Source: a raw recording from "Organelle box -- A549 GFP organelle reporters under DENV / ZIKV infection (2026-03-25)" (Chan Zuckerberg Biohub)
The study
Live human lung adenocarcinoma A549 cells, each well carrying one GFP-tagged organelle marker, were imaged in 3D every 6 h on a spinning-disk confocal under four conditions: two uninfected replicate wells, dengue virus and Zika virus. The collection pairs organelle reporters with label-free phase across these conditions.

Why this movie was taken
It is one field of an uninfected control well (A4), one of 17 uninfected fields with this marker; others come from infected wells C4 (dengue) and D4 (Zika). No virus was added here. Left: GFP-tagged SLC3A2, a plasma membrane marker, as a maximum projection that may not span the cells' whole depth, shown with gamma 0.7; the brightest parts can saturate. Right: label-free phase, reconstructed from brightfield, one plane. Scale 0.353 µm per pixel. Only 4 frames, at 0, 6, 12 and 18 h after the first; filming began a few hours after virus was added to the infected wells. Cells can move, divide or detach unseen between frames. Bleaching, drift and focus are not corrected. Fields of one well may overlap and are not independent replicates. The field was not chosen for what it shows and may be uneventful.

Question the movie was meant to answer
Without virus, do the membrane marker's distribution and brightness, and the cells' shape, number and arrangement, change over 18 h, and if so how?

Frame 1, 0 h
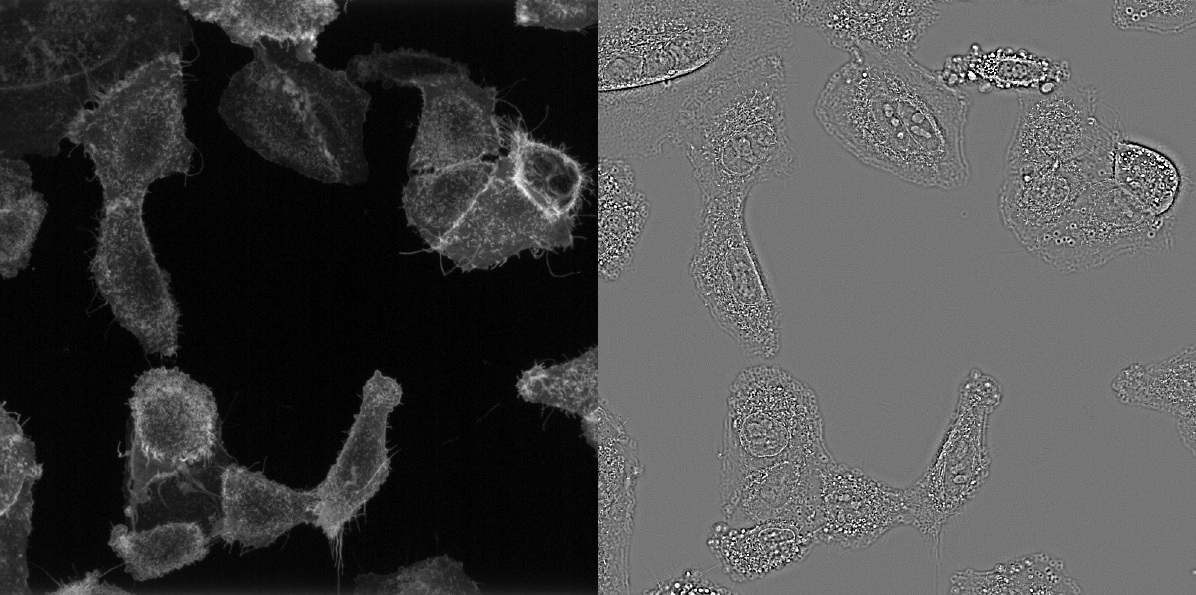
A549 cells, a lung adenocarcinoma line of alveolar epithelial origin, are spread sparsely here as single cells and small islands with bare substrate between them. GFP tags SLC3A2 (CD98 heavy chain), a single-pass glycoprotein known to pair with light chains such as LAT1 to exchange amino acids, and to bind β-integrins and support adhesion signalling (PMC10562705). Secretion, endocytosis and recycling normally hold it at the surface. Without virus, this well tests how much growth, crawling and division alone alter that membrane and the cells' arrangement.

At this start the marker outlines the cell surface, with short bright ridges and spots that are probably microvilli and ruffles, and fine filopodia at free edges. Contacts in the right-hand island are bright lines, as expected where two membranes meet edge-on. A dim patch beside that island already holds two nuclei with a seam between them, under a bright SLC3A2 ridge, so it is probably two closely apposed cells, perhaps recent daughters, or less likely one binucleate cell. One compact island cell has an intense rim, a dark interior and great thickness in phase, but no condensed chromosomes, so poor spreading fits better than mitosis. The elongated cell at the lower cluster's right end trails thin fibres, probably retraction fibres left by migration. Signal differs between neighbours, probably through expression as well as thickness: the very large cell at the upper left is dim although its domed centre, with at least two nuclei, is thick. Above the island, a narrow cell bordered by blebs looks stressed, possibly dying, even without virus.

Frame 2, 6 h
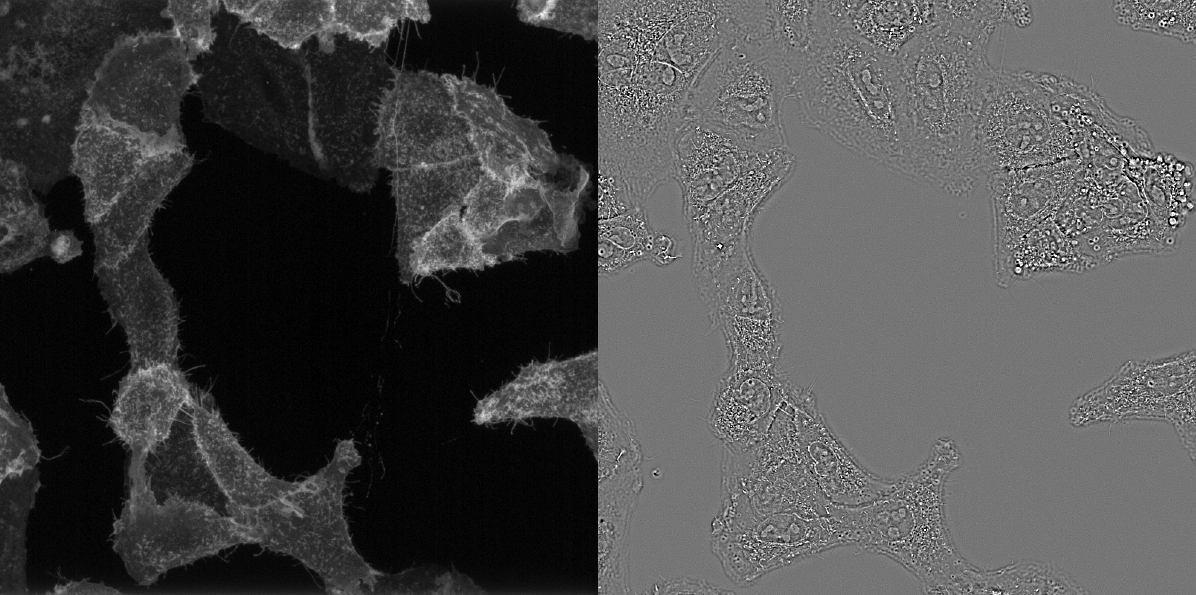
Without virus, the cells crawl, spread and perhaps divide, turning separate patches into a connected network. The left-hand chain now meets the lower cluster and has grown from two bordered cells to four, by division or arrival. The right-hand island touches the dim pair beside it. Those two dim cells, whose nuclei were pressed together at 0 h, have spread apart, each with its own nucleus and a bright contact between them; they may be sisters, but the pairing predates this interval. No mitosis was caught.

The right-hand island holds more cells, some overlapping, and the compact, bright-rimmed cell is no longer recognisable. It may have flattened or been covered by neighbours. The lower cluster's right-hand tip lies about 27 µm back from its former position, so that cell retracted or was replaced. Broken, SLC3A2-positive threads now cross bare substrate below the island, probably membrane torn from retraction fibres. They line up with straight fibres running over the island to the cells above, a track of roughly 170 µm; if one cell laid it, that cell crossed most of the gap within 6 h, in an unknown direction. The blebbed cell has left its place, but blebs at the island's outer edge leave its fate open.

SLC3A2 remains mainly on surfaces, protrusions and contacts; two round bodies over the large dim cell may be internal or lie on top. Brighter patches more likely reflect stacked or thicker membrane than greater expression.

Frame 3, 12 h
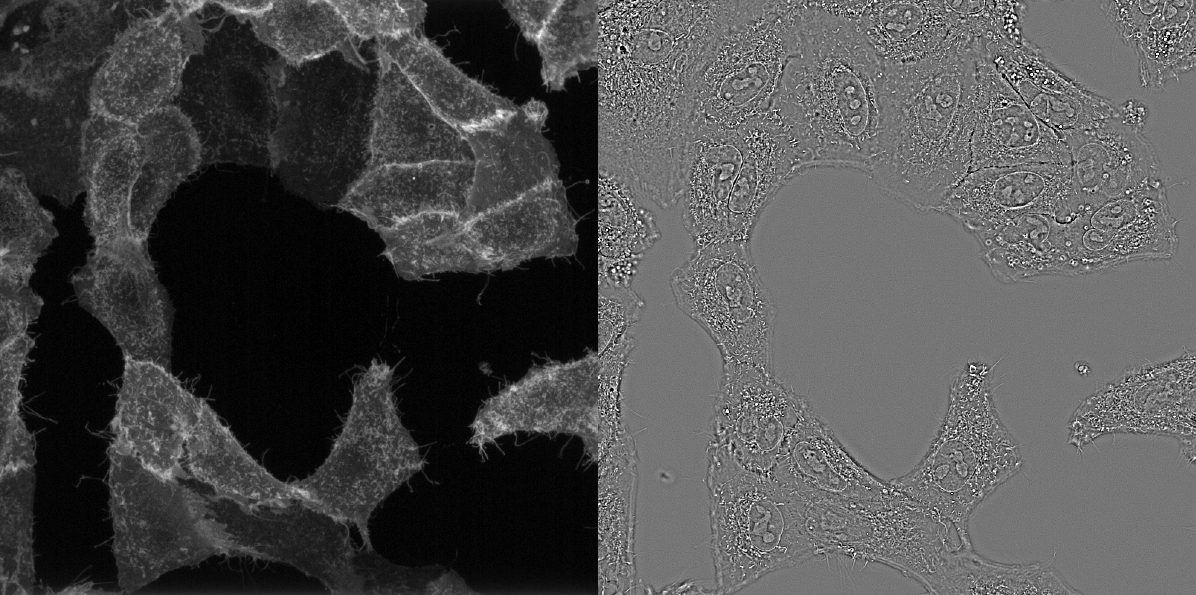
The uninfected cells keep remodelling through crawling and spreading, now with more orderly contacts. In the right-hand island, cells that overlapped at 6 h lie in a flatter sheet with distinct SLC3A2-lined borders and clear nuclei. Most edge blebs have gone, which fits recovery or re-spreading, though shedding or cell loss unseen between frames could also explain it. The two dim cells remain side by side, and their free edges form a smooth arc between the left-hand chain and the island, probably a taut actomyosin-rich margin.

The cell at the lower cluster's right end has advanced about 30 µm into the open space, carrying its nucleus with it and extending filopodia from its tip. It now covers the lower threads, while upper ones remain in place, supporting their identity as substrate-bound membrane remnants. Beneath it extends a thin, dim cell that was probably the dim cell enclosed in the cluster at 6 h: it carries about the same signal as before, so it seems to have shifted and spread rather than lost marker. The lower-left cell has also flattened, with only a slight fall in signal.

SLC3A2 still marks surfaces, protrusions and contacts. Over the large dim cell, several small round bodies are now visible, either internal or on top; no general internal shift and no division is identifiable.

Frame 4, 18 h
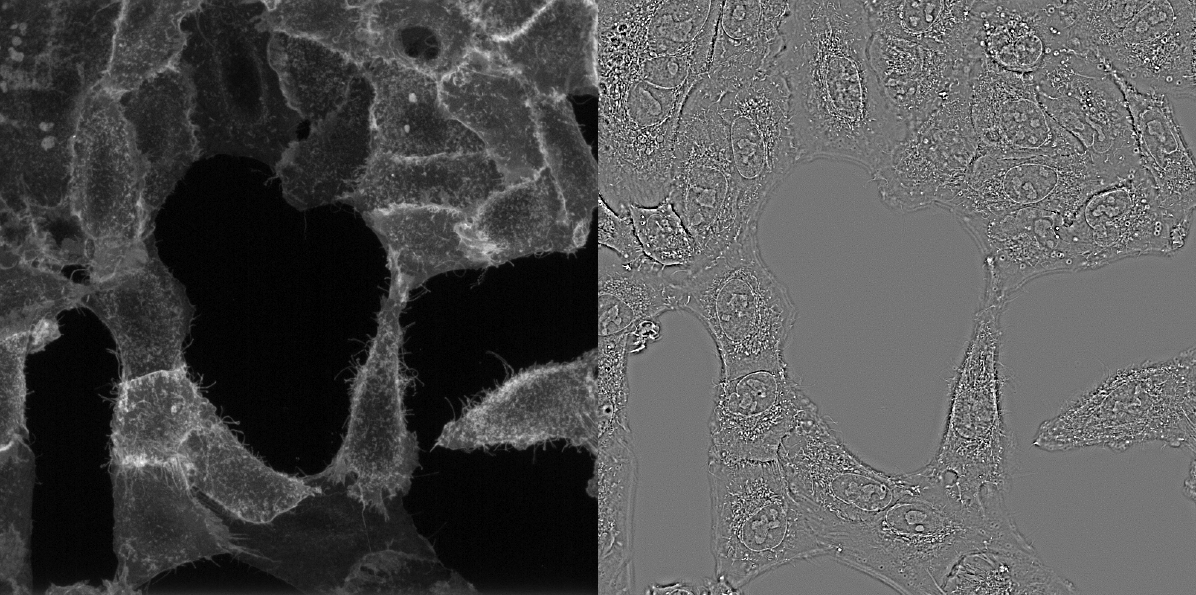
Without virus, the cells close their network further by crawling and stretching. The lower cluster's leading cell has narrowed and lengthened until its tip meets a tapered extension from the right-hand island, enclosing about 5,800 µm² of bare substrate in a ring of cells. The bridge follows the track of the upper threads, so those remnants may have guided it, though it could simply have covered them. On the left, cells now also reach the chain.

The smooth free margin has become notched: its left arc persists, but the right dim cell's place now holds brighter, overlapping cells with a small gap between them. Retraction, neighbours moving in or division could explain this, and it weakens the idea of one lasting actomyosin cable. The island keeps its bordered contacts and gains neighbours on its outer side, probably by migration. Above it, one cell is thick, with a marker-free centre in the projection; it shows no condensed chromosomes, so it is not evidently in mitosis.

SLC3A2 still mainly marks surfaces, contacts and filopodia. Two compact bright spots appear in one island cell, and larger round bodies, up to about 5 µm across, lie over the large dim cell; both could be endocytic compartments or membrane lying on top. Local brightness shifts where cells overlap or replace one another, but the average over marker-covered area is almost unchanged from 12 h.

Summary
SLC3A2 is delivered to, and recycled at, the surface of A549 cells, so the marker follows membrane as cells crawl, spread and build contacts. At 0 h the cells form small islands with filopodia, ruffles and trailing fibres; one cell near the right-hand island is blebbed, another is compact and bright-rimmed, and a dim patch already holds two apposed nuclei. By 6 h the left-hand chain has gained cells and joins the lower cluster, the dim pair has spread apart, and membrane threads mark bare substrate. By 12 h the right-hand island has settled from overlapping cells into a flatter sheet with distinct borders, and a smooth free margin spans its dim neighbours. By 18 h the lower cluster's leading cell has stretched to meet the island, enclosing the bare substrate, while the margin has become notched. Visible nuclei rise from roughly 20 to 30. Division and immigration could both contribute; no mitosis was identified here, although another field of this well shows a cell in anaphase at 6 h. Six-hour gaps hide most individual histories.

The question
This movie answers partly. SLC3A2 stays mainly on surfaces, protrusions and contacts in all four frames, with no field-wide redistribution; bordered contacts become more extensive, clearest at 12 and 18 h. Compact or round bodies, which become more evident after 0 h, are exceptions of uncertain location. Mean signal over marker-covered area rises only about 11% in 18 h, and three other uninfected fields range from a 5% fall to a 31% rise, so there is no consistent trend; overlap, focus and bleaching were not separated, and the faintest cells fall below the measurement's threshold. Shape and arrangement clearly change from separate patches to a connected network. Marker-covered area grows from about 39% to 65% of the field, and it grows in all three other uninfected fields too. These few fields cannot establish the wells' growth rate or normal range, nor what infection changes.

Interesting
1. SLC3A2-positive threads persist on substrate from 6 to 12 h, and the 18 h bridge follows their track. Cells may leave adhesive membrane that guides later migration. MDCK epithelial cells do leave long-lived footprints, including fibronectin and laminin, that steer later movement (PMC8257581). The threads are clear, but guidance here is a low-confidence idea. Minute-scale imaging, with threads ablated or compared with matched bare tracks, would test it.

2. The very large cell at the upper left and the dim pair carry much less marker than their neighbours. The large cell is dim even where phase shows a thick centre with clustered nuclei, so thin spreading is unlikely to be the whole cause; heritable or clonal differences in reporter expression could contribute. The difference is clear, the cause uncertain. Lineage tracking with antibody against total SLC3A2 and volumetric measurement would separate these.

3. Round SLC3A2-positive bodies, about 2–5 µm across, lie over that large dim cell at 6, 12 and 18 h, and are more numerous at the later times. They could be endosomes, macropinosomes or debris on top; the projection cannot decide, so confidence is low. In fibroblasts, internalised CD98 tends to recycle and associates little with EEA1 (PMC6058287), so long retention would be notable. Z-sections with dextran uptake and EEA1 or LAMP1 staining would locate them.

